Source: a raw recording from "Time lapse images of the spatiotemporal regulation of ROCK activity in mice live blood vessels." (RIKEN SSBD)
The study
Subcutaneous arterioles of living mice were imaged by two-photon microscopy before and after focal laser ablation, using FRET biosensors for ROCK, ERK or PKA or a smooth-muscle calcium sensor, with or without drugs.

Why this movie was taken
It is one of several control-group recordings with the ROCK sensor, for comparison with PBS, fasudil and hexamethonium. Top: total sensor fluorescence (grey; structure, not activity). Bottom: same field, FRET/CFP ratio over its baseline median, blue 0.8 through green 1.05 to red 1.3 (higher = more ROCK activity), dimmed where signal is weak, grey where a detector saturated. Channel identities are inferred. The sensor is in many cell types; oblique lumen streaks are probably moving blood cells. 37 frames, 5.01 s apart, 0 to 182 s; field 145 x 36 µm. Frames 1-10 are baseline; 11-12 are black, with ablation inferred in this pause; imaging resumes at frame 13 (62 s). Saved target: 59% across, 84% down each panel. One optical plane, spatially smoothed, no motion or focus correction; ratios are uncalibrated and unreliable in burned tissue and flowing blood.

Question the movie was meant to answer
Do vessel shape and the ROCK sensor ratio differ before and after ablation, and if so where and when?

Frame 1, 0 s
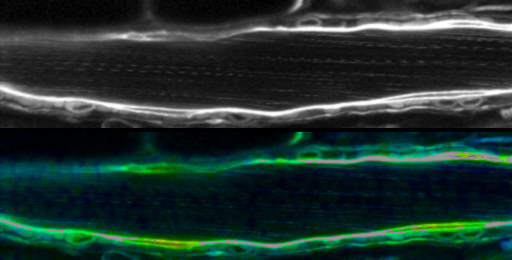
This is a subcutaneous arteriole in a living mouse, cut lengthwise, with blood flowing between its two walls. An endothelial sheet lines such a vessel, smooth muscle cells wrap around it and set its diameter, and connective tissue cells lie outside. ROCK, switched on by RhoA, inhibits myosin phosphatase, so muscle myosin stays phosphorylated and the muscle holds tension even without a further rise in calcium. The experiment asks whether a focal burn raises ROCK activity and narrows the vessel, and how far along the wall any response spreads.

The vessel is now open and perfused: its lumen is roughly 20 µm across, and dashed streaks running nearly along its axis are probably blood cells caught in motion. The brightest, gently undulating band lines the lumen, probably endothelium and closely apposed muscle that this section cannot separate. The dim-centred ovals outside it are probably muscle or perivascular cells whose nuclei contain less sensor.

The wall's ROCK ratio is mostly near its reference level, with modestly higher patches along both walls. Nothing has been injured yet, so these are resting variation or noise. The target lies on the lower wall, where detector saturation hides ROCK activity in the brightest band; readable ratios must come from neighbouring tissue.

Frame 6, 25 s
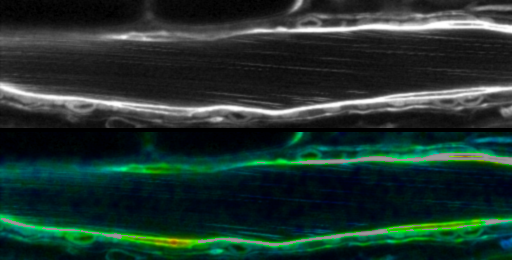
The arteriole holds nearly steady tone over these 25 s. Its lumen narrows only slightly, by about 0.6 µm or 3%, as both walls edge inward while nearby outside structures hold still. That is probably a small rise in tone or a slow drift of the vessel through the plane, far short of an active closure. Blood keeps flowing: the lumen streaks change in every image, from separate dashes to longer, slightly steeper lines. Line-by-line scanning would draw slower cells this way, so flow speed probably varies, perhaps with the heartbeat, but the streaks do not measure it.

The higher-ratio patches stay at the same sites, notably in the lower wall about a third of the way along and in both walls toward the far end. That persistence argues against pure random noise. Some cells may sustain more ROCK activity, but near-saturated signal could also bias these sites. The small extra rise in the first patch at 25 s is within frame-to-frame variation and borders saturated tissue, so it is not evidence of activation.

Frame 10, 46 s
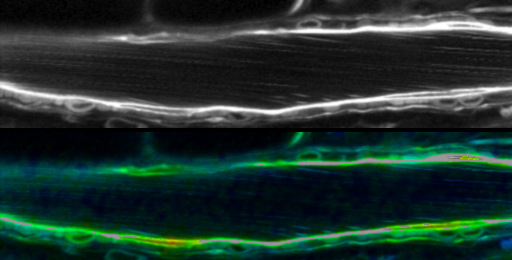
The arteriole reaches the end of its baseline with resting tone nearly intact. Its lumen has narrowed by about another 0.5 µm since 25 s, making just over 1 µm, or 6%, since the start. A slow rise in tone or a gradual shift of the vessel through the plane could explain so small a drift. At 40 s the lower wall's gentle bend near mid-vessel briefly flattened, then returned by 46 s. A passive shift from pulse or breathing, or a slightly different optical plane, explains that better than a contraction that came and went within about 10 s. A real response to injury must outlast such movement and far exceed the drift.

Blood still flows throughout. Beside the lower wall, streaks are repeatedly shorter and steeper than in the core, which fits slower cells near the endothelium, as expected from wall drag, though cells crossing the thin optical plane could also shorten them.

The higher-ratio patches stay in place while their peaks waver: the first softens around 35-40 s and recovers by 46 s. This supports reading the 25 s rise as fluctuation, and shows no spreading ROCK activation before injury.

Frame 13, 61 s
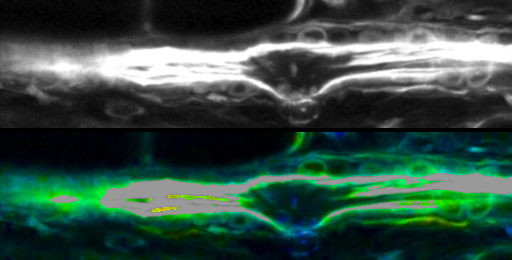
The arteriole has constricted hard on both sides of the burn, all within the 15 s pause in which ablation is inferred. Toward one end its walls have drawn together until almost no lumen remains; toward the other, only slits persist between folded layers. Landmarks outside the vessel hold their places, so a focus shift alone cannot explain this. Smooth muscle shortening this fast probably began with calcium entry, from spreading depolarization or nerve input; ROCK may help sustain it.

At the target, the lower wall stays near its original position beside a ring of debris, leaving a pocket about 30 µm long. The muscle there is probably killed and cannot contract. Flow streaks have gone, so blood is probably stalled; small bodies near the burn could be trapped blood cells or early platelets.

The bunched wall now saturates the detector, hiding ROCK activity where contraction is strongest. Some outer strands read higher, but tissue has moved into new positions there, and the low ratio at the burn is unreliable.

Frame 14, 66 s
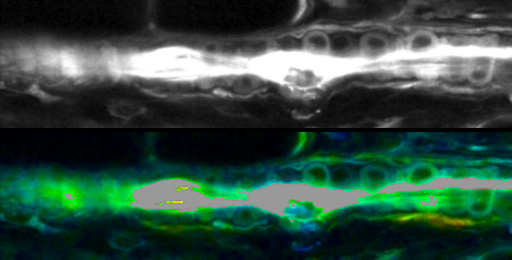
The arteriole has now nearly closed at the burn too, squeezing the pocket that was open at 61 s. The upper wall has moved down and the injured lower wall has lifted about 3-4 µm off debris that moved only about 1 µm. Dead muscle need not have shortened here: living muscle around the rest of the circumference and on either side could draw this segment shut. What is left of the pocket is a space roughly 10 µm across against the injured wall, holding granular material with a darker hollow beside it, probably trapped blood cells, early platelets or burned tissue.

The ring-shaped cells along the upper wall have become rounder and taller. That fits wrapping muscle cells cut across and thickening as they shorten, so the brightest band is probably mostly folded endothelium rather than muscle.

The rings farther along the vessel stay near the reference ratio, so their contraction shows no clear ROCK rise so far, and the ring facing the burn reads a little lower than at 61 s. The clearest increase is in a strand outside the lower wall, toward the far end, where the ratio has climbed from about 1.08 at 61 s to 1.11. Perivascular cells may be activating ROCK there, although tissue movement could contribute.

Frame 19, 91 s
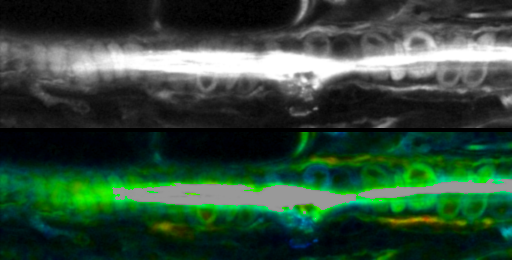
The arteriole stays clamped shut while its wall settles into a straighter, more even cord. The two bulges of folded lining merge between 76 and 86 s, and no flow streaks return. Rounded muscle profiles now appear along the lower wall on both sides of the burn, and cross-bands show muscle wrapping the vessel at the near end. A neighbouring cell outside the vessel vanishes at about 81 s, so part of this change is a new optical plane rather than fresh contraction.

ROCK activity now appears to rise in muscle. The upper-wall rings away from the burn climb from about 0.98-1.00 at 66 s to about 1.05 by 81 s, most of it before those cells brighten, while the ring nearest the burn falls to about 0.96, perhaps because heat damaged the cell or its sensor. Because closure came first, ROCK more likely sustains the contraction than starts it, although the sensor may lag.

Outside the muscle, the far lower strand keeps climbing to about 1.15-1.18, and an upper strand brightens in ratio gradually alongside it. The high patch outside the lower wall on the near side emerged with the plane change, so it is weaker evidence. At the burn, the leftover pocket has shrunk to a hollow a few micrometres wide, beside granular debris.

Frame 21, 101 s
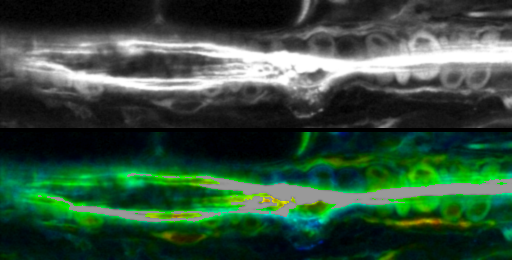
The arteriole begins to reopen on the near side of the burn while the far side stays clamped. The solid cord there splits into a spindle-shaped lumen by 96 s, and by 101 s it is about 8 µm across at its widest. Muscle relaxation, returning blood pressure or both could part the folded lining. The cross-banded muscle disappears and outside cells reappear in the same step, so a plane shift exaggerates the opening's speed, but the lumen still widens afterward. No clear axial streaks return, so flow is not shown to have resumed.

At the burn, a small pocket enlarges inside the wall and the debris bulges outward, as if pressure were pushing on weakened tissue.

Far-side muscle rings and the outer strand keep their raised ROCK ratios, consistent with ROCK holding that closure; the ring nearest the burn stays low. High ratios in the reopened lining border saturated signal, so they cannot show whether ROCK changed as it opened.

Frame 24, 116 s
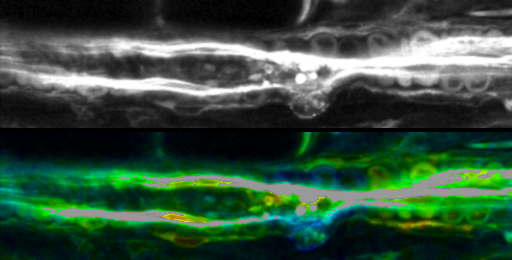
The arteriole's reopening now reaches the burn, mostly in one step between 106 and 111 s. The folded strands that plugged the lumen beside the burn disappear, and the near-side space runs into the injured pocket at about its earlier width, roughly 8 µm. Relaxing muscle and blood pressure probably peel the lining apart together, though rearranged muscle profiles suggest the plane also shifted. The lining begins to split at the far end too, but just beyond the burn the vessel stays pinched.

Blood is probably re-entering slowly: faint rounded bodies appear in the lumen, without clear through-flow. Brighter spheres and a ring-shaped body stay near the burn from 111 to 116 s, perhaps adherent blood cells or blebs from dying lining. Outside, the debris rounds into a speckled sac, possibly damaged wall pushed outward.

ROCK does not fall with reopening. In the upper far-side rings the ratio is still creeping up, to about 1.08-1.09, lower far-side muscle is level or slightly higher, and the outer lower strand stays high, while the ring facing the burn stays low. This fits ROCK helping to hold the side that is still clamped, and near-side relaxation that does not wait for ROCK to shut down elsewhere.

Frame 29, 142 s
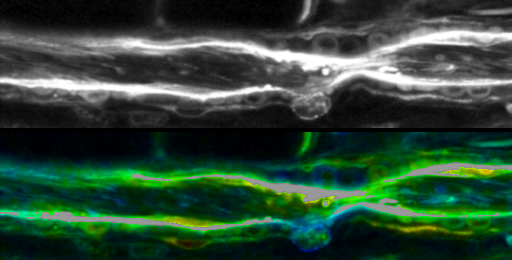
The arteriole reopens on the far side too, and blood flow probably resumes. First, at 121 s, the near segment beside the burn briefly shuts: its lumen drops from 7-9 µm to under 2 µm, its muscle profiles round and sit about 2 µm inward, and all of this reverses by 126 s. The same outside cells stay recognisable, so a plane change alone is an unlikely cause; falling pressure behind a momentary blockage could let the tense wall collapse, although a vertical shift of the vessel remains possible.

The far side stays mostly closed through 131 s and begins to split by 136 s. By 142 s its lumen is about 10 µm wide, while the near side has reached roughly 10-12 µm, both still far below the resting width. Opposite rows of far-side muscle move about 3 µm farther apart in that last 5 s, so the wall itself widens while its lining unfolds and thins. Oblique streaks strengthen on the near side from 131 s and fill both segments by 142 s. The narrow waist just beyond the burn persists, perhaps from contraction or damaged, stuck lining. Fewer bright bodies remain near the burn, and irregular ones now lie in the far lumen, perhaps carried through.

Upper far-side rings peak near 1.07-1.09 around 121 s and ease only slightly as the wall moves outward. The lower outer strand stays high, about 1.14, but the upper outer strand has faded toward its earlier level, so outer ROCK activity does not simply track vessel width.

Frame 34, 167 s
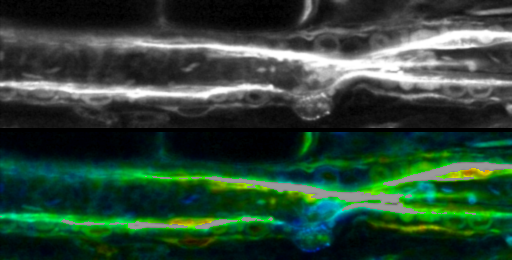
The arteriole now appears to be plugging at the burn as blood pushes through its narrow waist. Long axial streaks on the near side at 147-152 s show strong flow, which falters at 157 s, returns at 162 s and nearly stalls by 167 s, when short, scattered bodies replace the streaks. Meanwhile a granular mass begins at the injured wall at about 152 s and spans the lumen to the opposite wall by 157 s, as flow falters. It is still there at 162 s, but by 167 s its upstream half has gone and a compact remnant sits in the mouth of the waist. Its speed and position fit platelets gathering on exposed matrix, probably with trapped cells, although nothing here identifies them.

Just beyond the waist, ragged clumps change shape and are replaced, and by 167 s a knobbed strand trails into the far lumen. This suggests near-to-far flow that drags out or sheds parts of the plug, as clots at laser-injured arterioles are known to deform and embolize (PMC10771506).

The near side widens slightly, to about 11-12 µm, before easing back, while the far side holds steady, so muscle relaxation has slowed. The mass's low ratio cannot be read as low ROCK. The lower outer strand stays raised, the upper one has returned close to its early level, and wall muscle shows no new ROCK wave.

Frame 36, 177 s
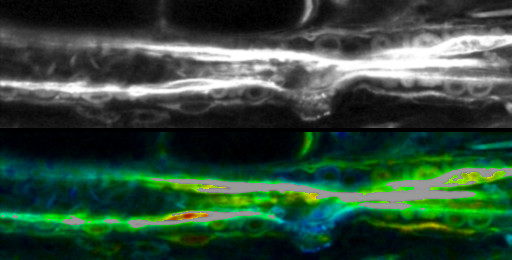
The arteriole's channel narrows again on both sides of the burn, and flow probably stays stalled. At 172 s pale clumps crowd the lumen just upstream. By 177 s a fold of lining arches off the near lower wall, cutting the opening there from about 11 µm at 167 s to 7 µm, while the lumen farther upstream changes less. On the far side, a thick band of lining now fills most of the reopened space.

The muscle moves as well as the lining. Near the burn, lower-wall muscle profiles shift about 2 µm inward and round up, and opposite rows of far-side muscle come about 2 µm closer, mostly between 172 and 177 s, while tissue farther out stays put. So the whole wall draws in and its lining folds. Low pressure behind a plug could let existing muscle tension close the vessel, since an arteriole shuts once that tension exceeds the pressure inside (PMC12941644). Renewed contraction or a vertical shift of the vessel could also contribute.

At the burn, the granular mass stays lodged at the waist with a dark gap on its upstream side, so it is not a full-width plug along the whole injured stretch, and some of it may be folded lining.

The high ratio in the near fold borders saturated signal, so it does not establish ROCK activation. The lower outer strand remains raised, and readable muscle shows no clear new wave.

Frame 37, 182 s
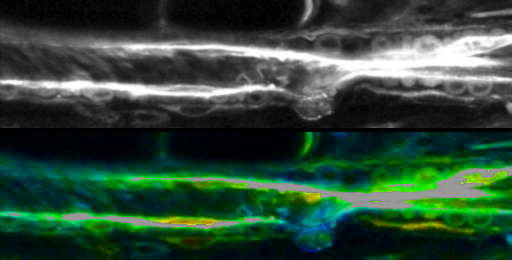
The arteriole ends the recording with blood pressing into the near side while the far side closes further. The near lower fold flattens back against the wall, its muscle profiles move outward about 2 µm and flatten, the lumen there widens from about 7 to 10 µm, and steep oblique streaks return upstream. So quick a reversal favours returning pressure over a cycle of muscle contraction and relaxation. Beyond the waist, the lining merges into a thicker band and its slit nearly disappears, while opposite rows of far-side muscle draw closer again, to about three quarters of their separation at 162 s. The far wall as a whole is therefore narrowing, not just its lining. A partial obstruction at the burn, where the granular mass persists, could starve this segment of pressure and let muscle tension shut it, though renewed contraction is equally compatible. Zigzag lines just upstream are probably slow bodies or tethered strands moving during the scan.

The near fold's ratio drops as it flattens, supporting the earlier doubt about its ROCK signal. The outer far-side strand below the vessel remains raised. Overall, constriction appeared before the gradual, local ROCK rise in readable far-side muscle, and no spreading ROCK wave was seen; saturation and plane shifts leave the most contracted wall unresolved.

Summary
An arteriole's diameter reflects smooth muscle tension pulling against blood pressure. Calcium-driven myosin activity can narrow it quickly, and ROCK can prolong tension by inhibiting myosin phosphatase. From 0 to 46 s this vessel stayed about 20 µm wide and perfused, narrowing only about 6%. By 61 s, after the inferred burn, it had nearly closed on both sides, leaving a pocket at the injured wall that was squeezed almost shut by 66 s. Muscle profiles rounded as the lining bunched together. Readable far-side muscle then showed a gradual ROCK-sensor rise, clear by 81 s and highest near 116-121 s. The near side reopened from 96 s, the burn region by 111 s and, after a brief near-side closure at 121 s, the far side from 136 s, reaching about 10-12 µm with flow probably returning. From 152 s a granular mass, perhaps platelets, trapped cells and folded lining, grew at the burn, spanned the lumen by 157 s and partly broke down by 167 s, while flow became intermittent. By 182 s the near side was open at about 10 µm, while the far side had largely closed again, its muscle drawing inward as well as its lining. Relaxation, pressure and obstruction probably all shaped this partial recovery.

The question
The movie answers partly. Vessel shape clearly differs: the lumen is wide at 0-46 s, nearly closed on both sides at 61 s, almost shut at the burn by 66 s and incompletely reopened at 142 s. Sensor ratio also differs, but locally. It rises from about 1.00 to 1.11 in an outer far-side strand by 66 s and to 1.15-1.18 by 81-91 s; in upper far-side muscle rings by 81 s, about 5-7% above their 66 s level; and transiently in an upper outer strand, which fades by 182 s. The ring nearest the burn falls instead. No spreading ROCK wave appears. Saturation hides the most contracted wall, tissue moves between planes, and the 15 s gap hides onset. One vessel cannot show that ROCK caused the constriction. In one fasudil recording from the same dataset the vessel was also clamped when imaging resumed, but regained about 80% of its resting width within about 30 s. That fits ROCK sustaining rather than starting closure, although that recording's longer pause and possibly repeated shots prevent a direct comparison.

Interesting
First, the outer strand beneath the far wall keeps a high ratio from 66 to 182 s while the lumen closes, opens and closes again. Perivascular cells may sense injury independently of muscle tone. I am moderately sure of the signal, but not of cell identity; lineage markers, volumetric imaging and a ROCK-insensitive sensor would test it.

Second, the muscle ring nearest the burn drops to about 0.95 while rings farther away rise to about 1.08. Sublethal damage may block ROCK activation. Confidence is low to moderate, because heat could alter the sensor and this ring also dims; low ratios beside the burn recur in other control recordings. Viability dye, calcium imaging and graded ablation would separate these.

Third, the far side closes again by 182 s while the near side reopens, with a mass between them. Opposite far-side muscle rows come about 4 µm closer between 162 and 182 s, so the whole wall narrows. Partial plugging may lower downstream pressure until existing muscle tension shuts the vessel, although renewed contraction, or the vessel shifting relative to the plane, is possible. Confidence is low to moderate; labelled platelets, plasma dye and flow measurement, with and without platelet inhibition, would test it.

